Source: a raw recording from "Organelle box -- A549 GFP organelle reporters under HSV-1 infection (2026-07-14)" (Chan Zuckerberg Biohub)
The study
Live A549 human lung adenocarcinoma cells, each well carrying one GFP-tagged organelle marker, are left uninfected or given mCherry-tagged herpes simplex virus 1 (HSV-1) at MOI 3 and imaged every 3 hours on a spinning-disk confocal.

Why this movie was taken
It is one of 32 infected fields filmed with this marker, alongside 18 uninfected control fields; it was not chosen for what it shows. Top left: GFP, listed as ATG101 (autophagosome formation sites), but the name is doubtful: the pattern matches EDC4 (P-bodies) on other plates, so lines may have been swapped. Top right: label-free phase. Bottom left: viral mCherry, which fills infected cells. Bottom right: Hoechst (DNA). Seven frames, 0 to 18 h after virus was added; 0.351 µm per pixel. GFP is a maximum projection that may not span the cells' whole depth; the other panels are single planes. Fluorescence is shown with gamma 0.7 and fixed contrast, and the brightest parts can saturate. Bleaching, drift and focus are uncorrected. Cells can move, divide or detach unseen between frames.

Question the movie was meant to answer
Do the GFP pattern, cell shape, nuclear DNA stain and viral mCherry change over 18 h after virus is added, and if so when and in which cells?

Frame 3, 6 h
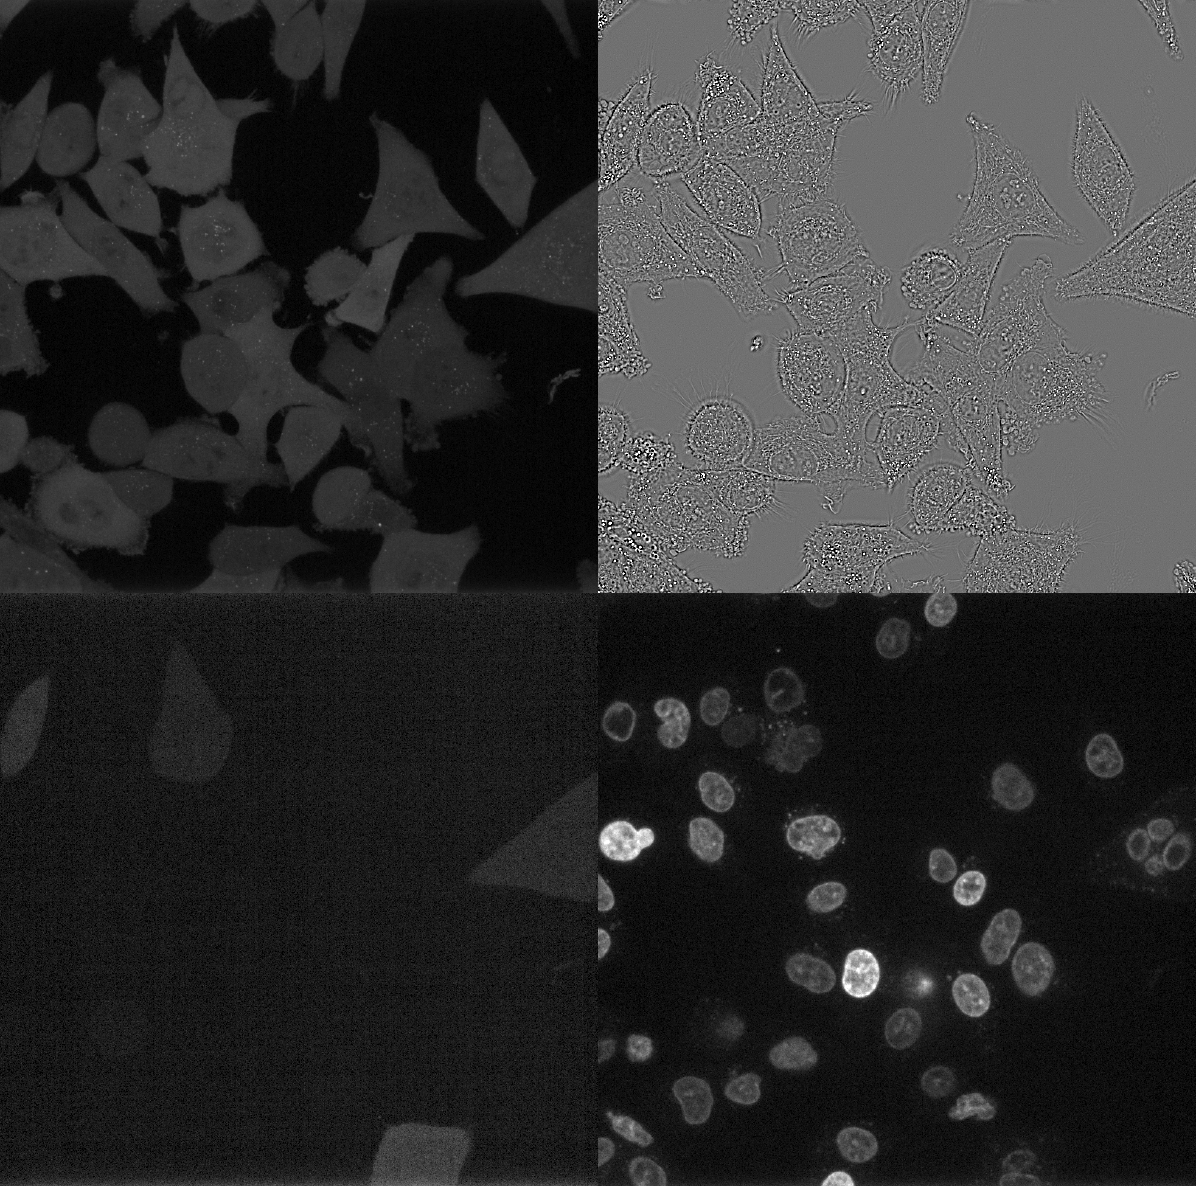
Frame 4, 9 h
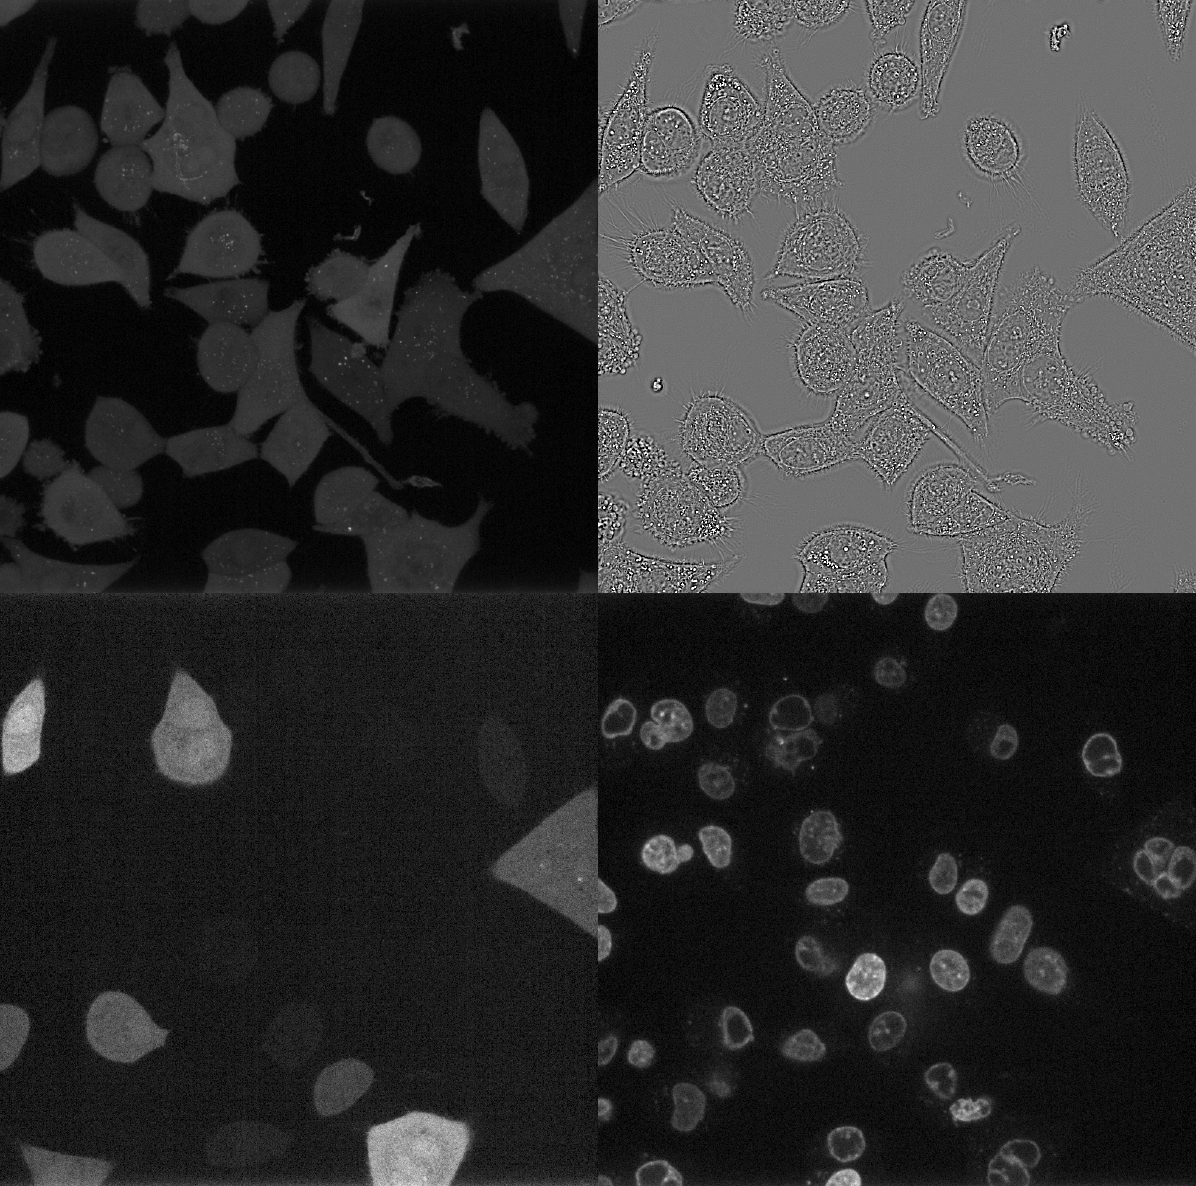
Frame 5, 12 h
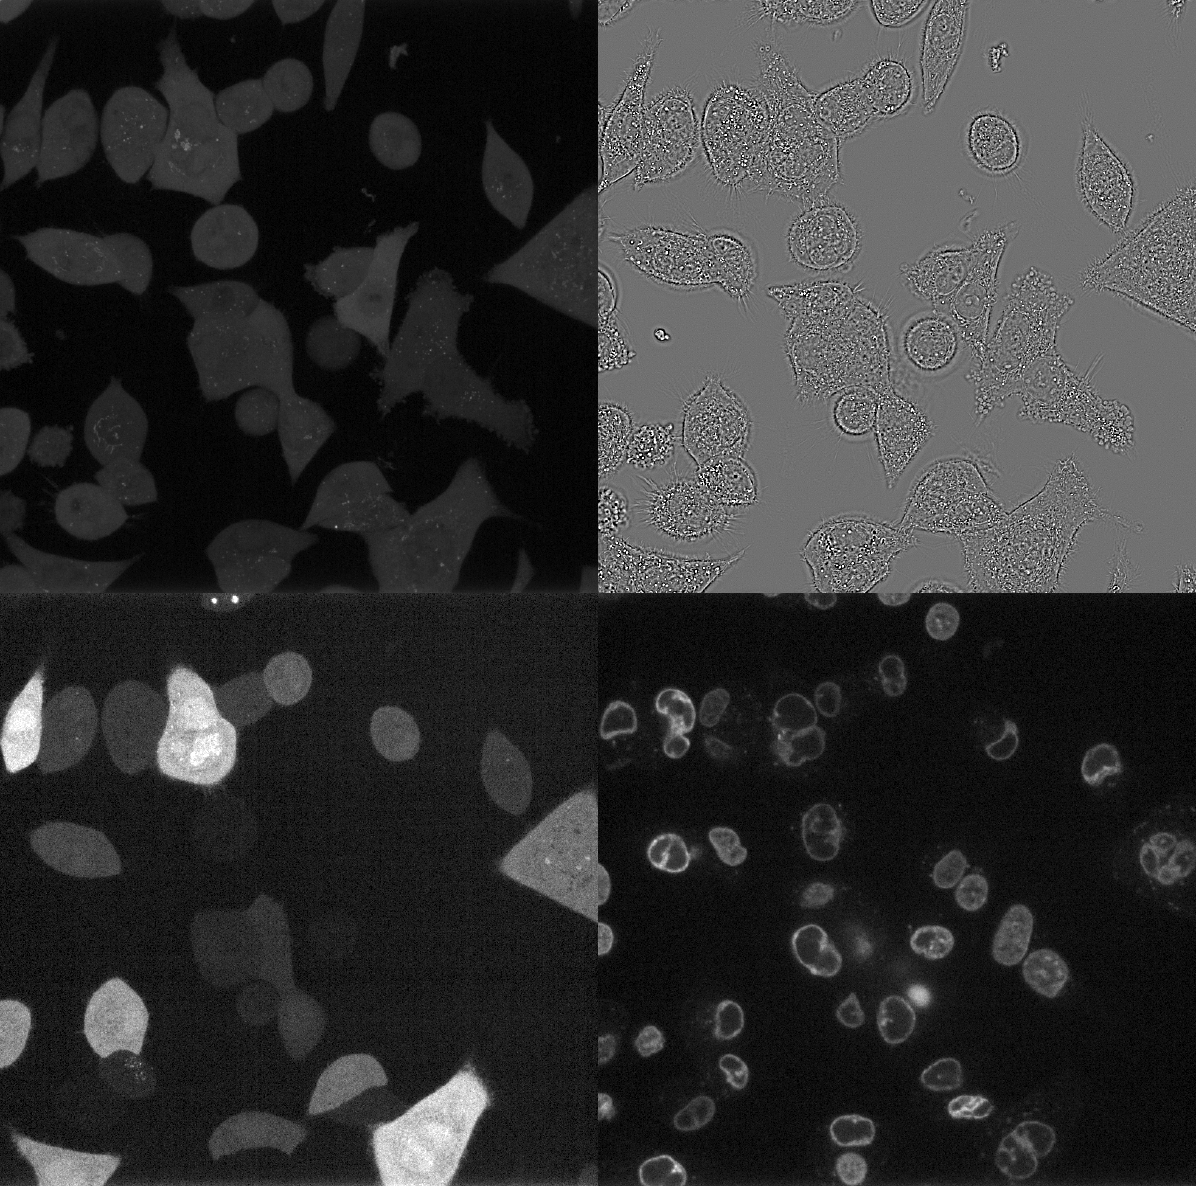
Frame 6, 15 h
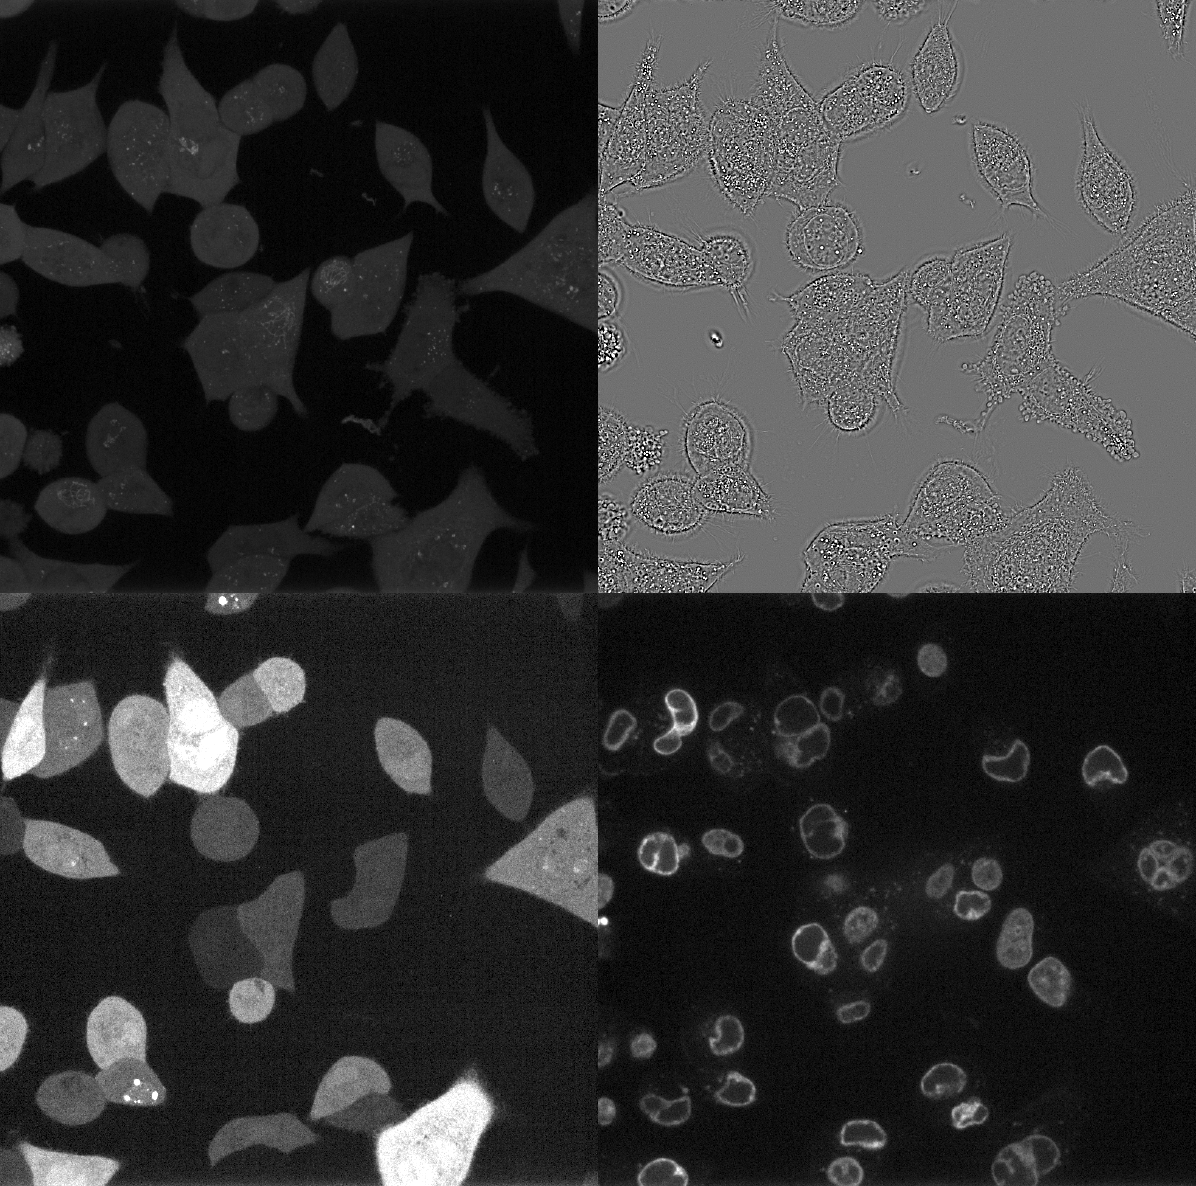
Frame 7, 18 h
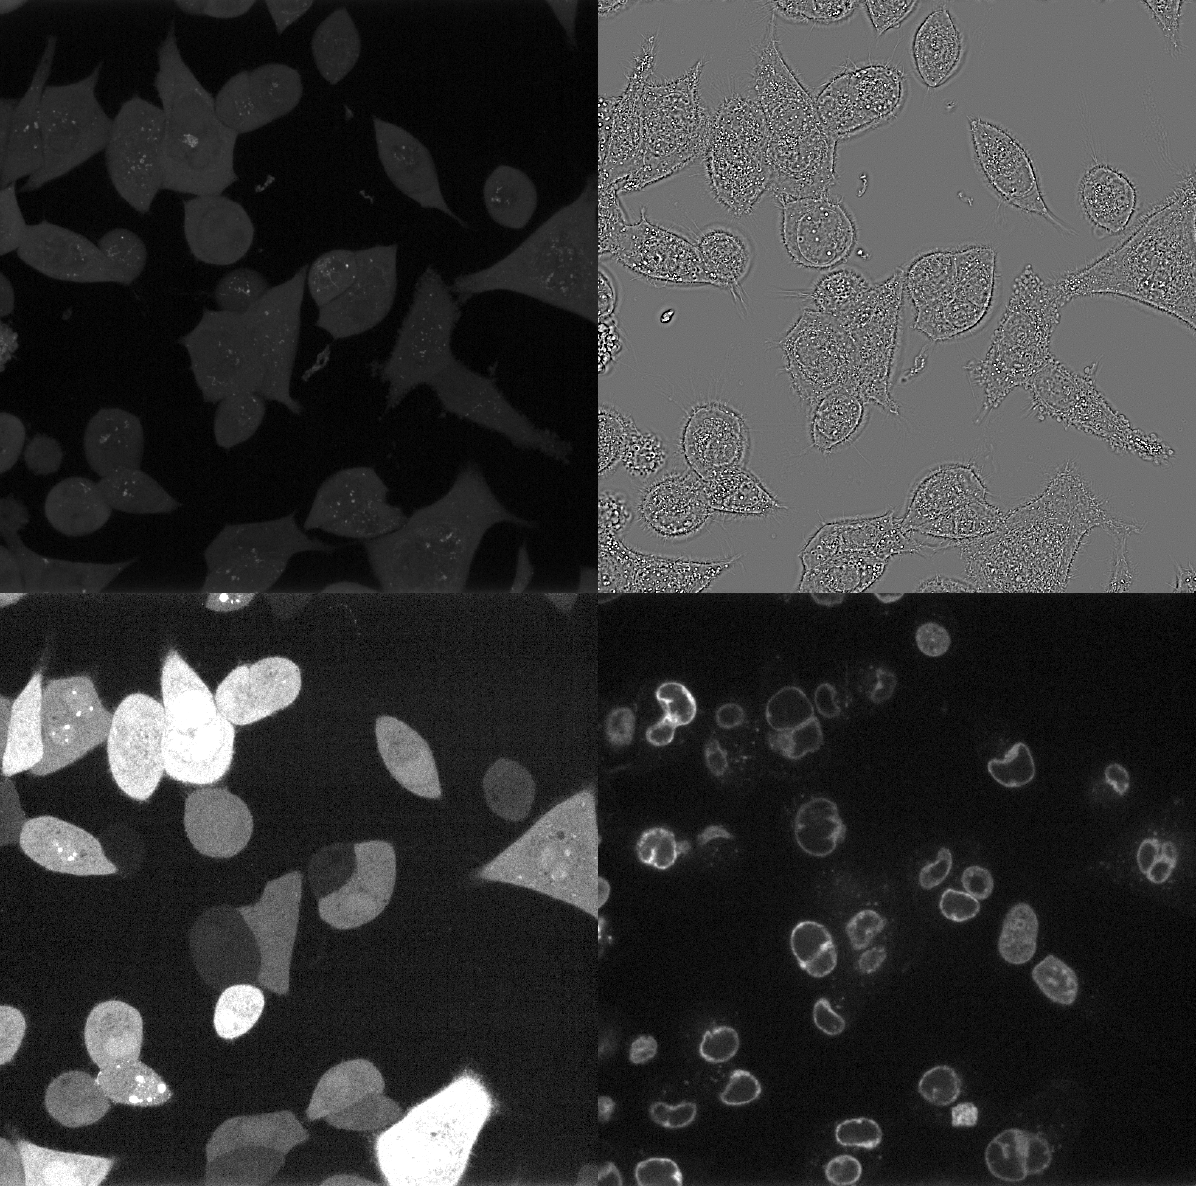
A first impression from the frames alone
Probable fusion of a reporter-negative cell with an infected neighbour, followed by chromatin loss from the second nucleus. At 12 h a bright-GFP, mCherry-negative cell touches a dim-GFP round cell with a trace of mCherry. By 15 h one outline holds both nuclei with even, intermediate GFP and even mCherry, one nucleus textured and one rim-stained. By 18 h the textured nucleus has also hollowed and mCherry has risen. Intermediate GFP is the expected result of mixing two cytoplasms. This would be a natural test of whether a nucleus can be infected through shared cytoplasm without a separate entry event, although that nucleus may already have carried viral genomes.

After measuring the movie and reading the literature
Herpes-infected cell fuses with neighbour; second nucleus then empties
Between 12 and 15 hours, one herpes-infected lung cancer cell most likely merged with a neighbour that showed no viral colour, and within three more hours the neighbour's nucleus took on the hollow, infected look, a sequence also seen in two of three nuclei in one giant cell in another well.

What cannot be tested here comes first. There is no membrane dye, fusion block or genome label, so continuity of cytoplasm is inferred, and how the second nucleus became infected stays open.

Herpes simplex virus carries its own fusion machinery, and infected cells sometimes fuse with neighbours. At 12 h two cells touch: one GFP-bright without detectable viral mCherry, the other round, GFP-dim, with a faint mCherry trace (50.4 against about 36). At 15 h one outline holds both nuclei, one textured and one rim-stained. GFP is intermediate and even, and mCherry matches around both nuclei to about 2%; at the adjoining third cell it steps threefold. GFP over the bright cell's nucleus fell to 0.645, the largest fall of 280 matched pairs.

Could the data format have produced this? GFP is a maximum projection, so totals are only roughly conserved (0.85), but overlap would keep the brighter value, not dim it. mCherry and Hoechst are single planes, so neither evenness nor hollowing shows the whole depth. Three-hour gaps hide the moment of fusion.

The second nucleus was textured at 15 h (1.47, within the control range) and hollow at 18 h (3.03).

In field_D_3_6, one of three other infected movies, a giant cell with hollow nuclei gains three textured nuclei. Two of three are hollow one frame later; the third is not, two frames later. In a second event mCherry falls from 408 to 171 as the outline grows, though summed mCherry also falls and is uneven. I saw no clear event in two other infected fields or two controls, by eye.

Overall, 3 of 4 nuclei that joined infected cytoplasm hollowed within 3 h, against 11 of 104 reporter-negative and 8 of 33 trace-positive textured nuclei. That fits infection through shared cytoplasm, but several measurements do not favour it. Textured nuclei at mCherry 60-90 hollow as often (3 of 4). The unfused third cell's nucleus hollowed in the same interval (1.30 to 2.53). The second nucleus's index at 12 h (1.65) was no lower than the infected donor's (1.60). Three of the four nuclei share one cell.

No paper accompanies the record. The nearest paper I opened describes HSV-1 fusion as rare, with mutants and drug treatment promoting it; some isolates fuse more, and the strain here is unstated. Chromatin marginalisation is established. What I did not find in the openly licensed literature is the live sequence of nuclei hollowing at different times within one HSV-1 fused cell. This is a well-supported example of a known phenomenon; its cause and the route of nuclear infection are untested.

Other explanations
1. Two overlapping or tightly apposed cells, no fusion (about 5%). Against: overlap cannot lower the bright cell's maximum-projected GFP by about 40%; single-plane mCherry is even where a real boundary steps threefold. For: no membrane dye, 3 h gaps.
2. Bright cell independently turned mCherry-positive and lost GFP while the dim cell left and another nucleus entered (about 3%). Against: nuclei conserved, GFP loss an outlier.
3. Binucleate cell from failed division. Against: separate donors with different GFP at 12 h.
4. Fusion real, but the second nucleus already carried viral genomes and hollowed on its own schedule (about 50%). For: MOI 3; the unfused neighbour hollowed in the same interval; the index was already 1.65 at 12 h, no lower than the donor's 1.60; 11 of 104 reporter-negative nuclei hollow in 3 h anyway. Against: no mCherry before fusion, but a reporter can lag.
5. Hollowing from focus shift. Against: a nearby mCherry-negative nucleus stays at 1.09 and 1.08, and two different indices agree. Not excluded fully, since Hoechst is one plane.

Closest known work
Nearest: PMC5962101 (opened at passages): HSV-1 fusion and PTP1B; says fusion is rare in HSV-1 infection, that syncytial mutants and salubrinal-treated wild type fuse cells, and that a gB syncytial mutant prefers uninfected neighbours. Same: infected cell fusing with a neighbour. Differs: the passages show fixed or endpoint assays, mainly in Vero cells, not one live event with nuclear fate. Left as new: only the live sequence of staggered hollowing of nuclei in fused A549 cells.
PMC10675736 (opened at passages): isolate-dependent syncytia in fixed Vero cells at 24 h; even the less fusogenic isolate shows a little fusion.
PMC13556964 (opened at passages): review of syncytium-forming HSV-1, including fusion with adjacent uninfected tumour cells.
PMC6832731 (opened at passages): HSV-1 chromatin marginalisation as replication compartments grow. Same: hollow, rim-stained nuclei. Differs: no fused cells in the passages read.
PMC5676043 (opened at passages): single-cell HSV-1 time-lapse; my search words found no fusion passage.
PMC5378911, PMC10892784, PMC4431828 (not opened; abstracts only): chromatin marginalisation, hyperfusogenic gB, VZV syncytia.

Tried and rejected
A rim/centre index with a fixed threshold did not separate infected from control nuclei and was replaced by a local-threshold version and a ray index at hand-placed centres (control 95th percentile 1.77, 99th 2.64). A GFP test with perinuclear rings picked up background around rounded cells, and in it 24 of 293 pairs fell to 0.62 or below, so it gave no support; GFP over the nucleus replaced it. A a check colour overlay wrapped in 8-bit arithmetic and was discarded. A check 'rightnb' ROIs and the frame 5 'bright' ROI fell partly on background or an edge and were not used. A second possible fusion in the main field (middle group, 12-15 h) is ambiguous because donor nuclei were out of focus, and is not counted. Fusion was not counted exhaustively; other movies were screened by eye.

